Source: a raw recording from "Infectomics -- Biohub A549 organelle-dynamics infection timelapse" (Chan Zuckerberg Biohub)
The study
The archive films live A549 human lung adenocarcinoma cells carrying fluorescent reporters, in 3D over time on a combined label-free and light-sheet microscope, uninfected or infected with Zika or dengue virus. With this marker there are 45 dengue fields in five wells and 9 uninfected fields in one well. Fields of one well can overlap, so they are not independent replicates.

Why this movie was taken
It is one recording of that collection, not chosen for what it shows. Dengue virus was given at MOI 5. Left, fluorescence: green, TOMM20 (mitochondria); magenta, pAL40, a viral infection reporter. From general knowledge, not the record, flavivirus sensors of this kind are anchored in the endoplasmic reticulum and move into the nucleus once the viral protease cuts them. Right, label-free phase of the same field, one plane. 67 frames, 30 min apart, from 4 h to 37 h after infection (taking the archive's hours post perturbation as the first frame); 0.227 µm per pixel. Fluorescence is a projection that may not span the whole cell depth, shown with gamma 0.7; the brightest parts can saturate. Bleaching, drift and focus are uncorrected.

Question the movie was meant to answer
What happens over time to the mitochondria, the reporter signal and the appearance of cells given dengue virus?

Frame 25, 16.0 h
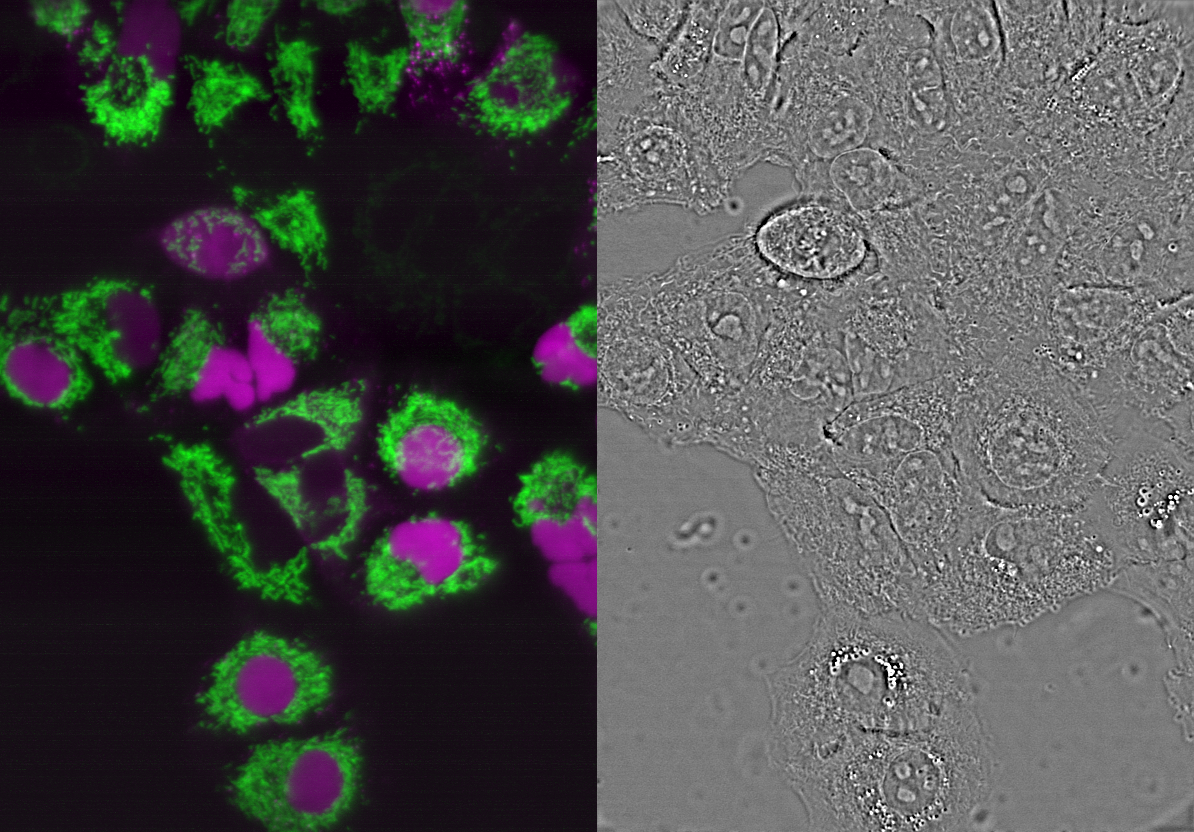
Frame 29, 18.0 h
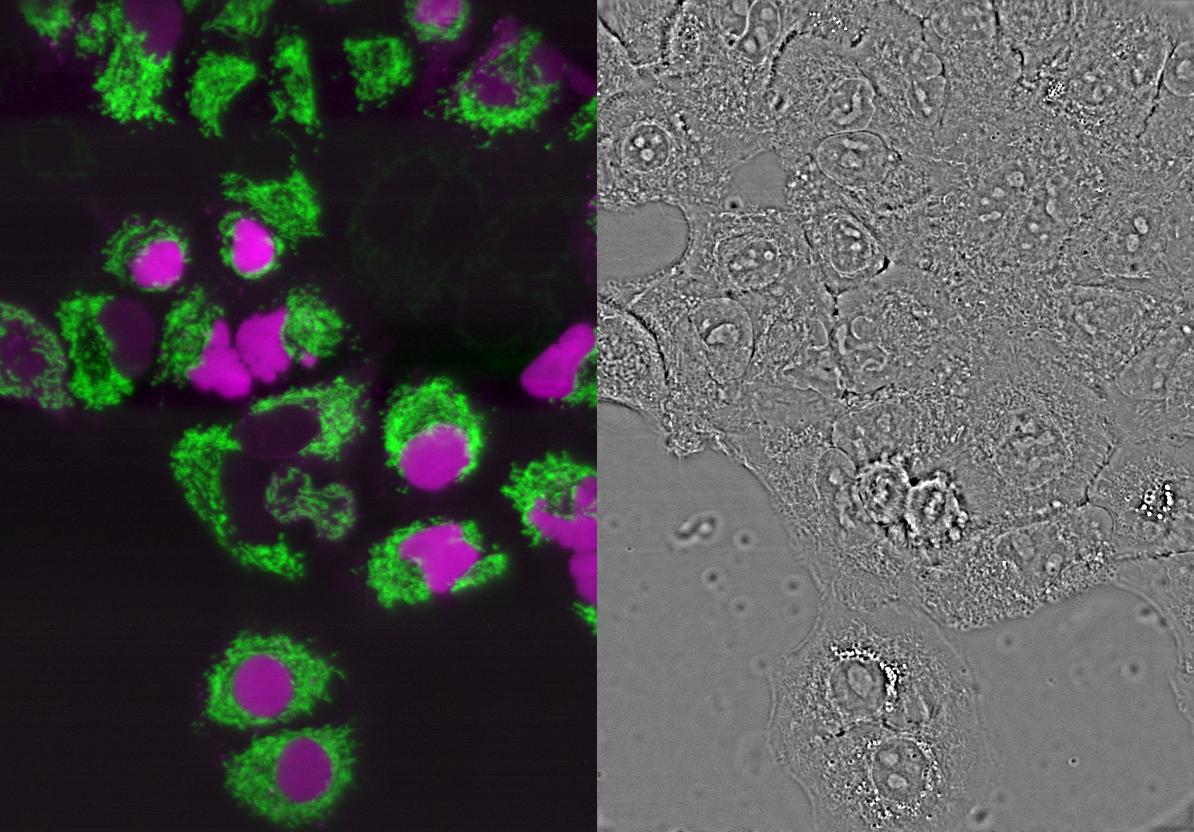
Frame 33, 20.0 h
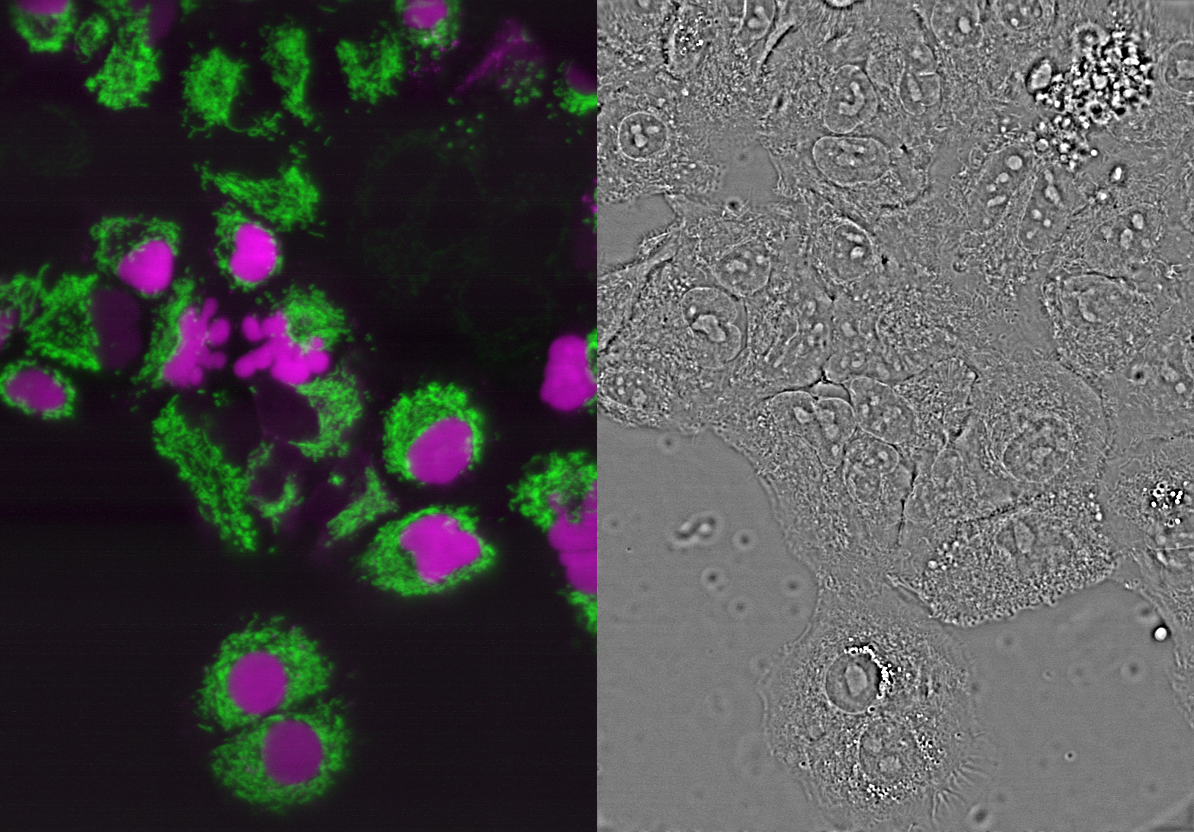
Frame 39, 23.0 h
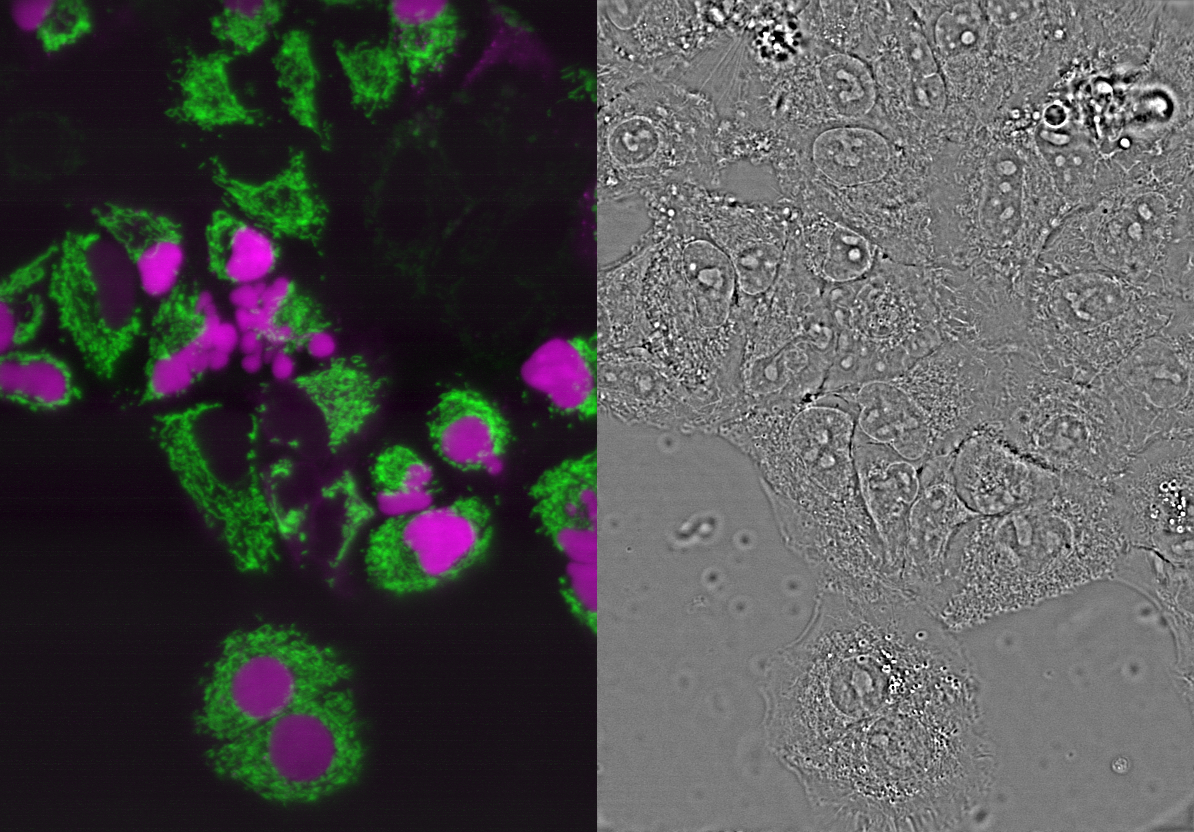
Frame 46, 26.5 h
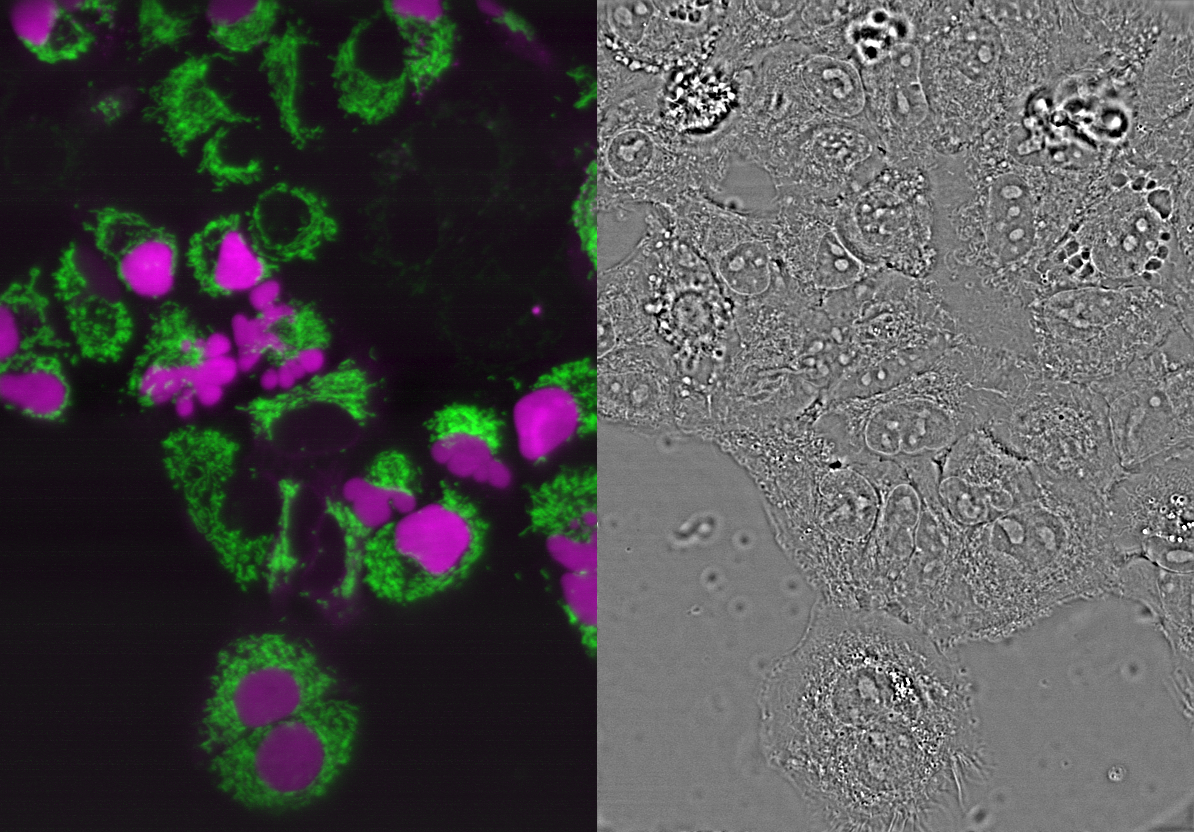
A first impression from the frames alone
Sister nuclei become flower-like together after re-importing reporter, with lobes arranged around a compact mitochondrial patch. Seen: both daughters rebuild compact reporter-filled nuclei at 15.0 h. These become notched by 16 h, petal-like by 19-20 h and grape-like by 23-28 h, with the lobes around a dense TOMM20 patch. Deformation therefore grows for hours after mitosis, and both sisters share it. Two other reporter-bearing sister pairs also deform; one of them largely recovers, while the reporter-rich cell's daughters stay oval. Faulty segregation would be expected to leave its mark at mitotic exit and need not match between sisters. The slow, matched, organelle-centred course suggests an inherited soft lamina or envelope pulled by centrosomal microtubules or dynein (inference). Whether dengue protease or ER remodelling weakens the envelope is a guess.

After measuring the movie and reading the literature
Sister nuclei become lobed hours after cell division
In one family in a dengue-treated well (1 of the 4 sister pairs examined in this movie), both daughters rebuilt compact nuclei after an apparently two-way division, and over about six hours these spread and became grape-like lobes beside a dense patch of mitochondria; the cause is untested and nothing ties it to the virus.

No test of cause could be run here: there is no lamin, DNA, microtubule or centrosome marker, and uninfected nuclei are visible only as dark holes. What follows is one family, 1 of the 4 sister pairs examined in this movie.

The shape is real. A large flat cell with reporter in a smooth oval nucleus formed a metaphase-like plate at 14.0 h and was two cells at 14.5 h. The nuclei were notched as they refilled, yet compact at 15.0 h, with solidity 0.93 and 0.98. By 20 h both were near 0.8 (0.75 with a fixed threshold). The pair's lobe count rose from 2 to 8 and its joint area 2.2-fold by 21.5 h. A neighbouring reporter-rich pair stayed at 0.96-0.98 under the same measurement over its first hours. Two further pairs deformed mildly, one rounding up again by eye.

Several results limit the story. After about 21 h the change is not steady: the left sister's solidity rises and falls, and it later looks smoother. Many lobes point away from the mitochondrial patch at 20 h; a partial wrap comes later, and I judged this by eye only. The fluorescence is a projection, so it could stack lobes, hide bridges or place mitochondria falsely inside a ring, and some of the area growth is flattening after division. It is unlikely to have made the lobes themselves, because single-plane phase shows the folds and nucleolus-like bodies.

The cause is open. A soft nucleus deformed by microtubules or crowding fits the timing and published mechanics. Separately wrapped chromosome groups that spread apart would look much the same, and the 14.5 h notches favour them. Matched sisters do not decide it, since an abnormal mother would affect both; abnormal ploidy itself is not shown. Slippage is excluded because two daughters formed.

A dengue cause has no support beyond the well's treatment. By eye most reporter-positive nuclei in the other dengue fields are oval or mildly notched, though I did not count them. In 2 of 3 other dengue movies a large cell had several nuclear compartments before reporter entry, and 1 of 2 uninfected movies holds a two-lobed nucleus. The full course was not seen in those 3 dengue and 2 uninfected movies, but they were sampled, and the uninfected view may miss it.

The record has no paper. The nearest paper opened is PMC13672370; what remains new is one live, sister-matched example after a completed division.

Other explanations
1) Chromosome mis-segregation or separately wrapped chromosome groups that touch at first and spread apart (about 0.3). For: notches at 14.5 h, nucleolus-like bodies in many lobes, and a shared abnormal mother would make sisters match. Against: plate-like metaphase and solidity 0.93-0.98 at 15 h. Not testable at 30 min without a DNA marker. 2) Dengue-driven weakening of the envelope (about 0.1). For: the mother had nuclear reporter; dengue NS2B3 is reported to cleave nucleoporins (PMC7354628, abstract only). Against: 1 of 4 reporter-bearing pairs strongly lobed, the brightest pair oval (one pair; brightness does not measure infection), and two cells elsewhere lobed before reporter entry. 3) Early apoptotic fragmentation (about 0.05): lobing lasts about 15 h in flat cells; the right daughter blebs only at 34.5-35 h. 4) Projection or reporter artefact as the whole cause (about 0.05): phase shows folds and nucleoli. 5) Mitotic slippage is excluded for this division, since two daughters form.

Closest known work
Nearest opened: PMC13672370 (passages): tetraploid RPE-1 nuclei after mitotic slippage are softer and deformed by microtubules in G1; same kind of deformation, but without division, sister pairs or infection. PMC7072206 (passages): excess TPX2 gives doughnut-shaped daughter nuclei from telophase, with centrosome and Golgi often inside and defective lamin B1; post-mitotic and organelle-centred like this, but a ring set at exit; it cites Verstraeten 2011 for donut nuclei. What is left as new is small: one live family in which both sisters of a completed division go from compact to many-lobed over about 6 h. PMC9640912 (passages): similar dengue reporter; the passages read mention no lobing. Abstract only: PMC516025 (cytoskeleton and lobed HL-60 nuclei), PMC11786023 (microtubules and malleable cancer nuclei), PMC7354628 (dengue NS2B3 and nucleoporins).

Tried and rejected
Global solidity screen: mixed touching nuclei and ER signal (11-27% class of low values in every field), so its rates are not used; it neither supports nor excludes commoner lobing. The size list in a check was preselected for solidity above 0.94, so it says nothing on how many nuclei are oval; my first draft cited it wrongly for that. Lobe counts after frame 46 are dropped as evidence of growth because the neighbouring bright nucleus enters the counting box and the box clips the left lobes; the fall to 4 at 30 h is still listed. Rounded-cell detection was too noisy. Failed tracking discarded: right reporter-rich sister after 22 h, left 22 h sister, left flower sister at 18.5 h. A check joint values fall partly because the sisters touch. Searches for dengue-induced nuclear lobing gave no match.

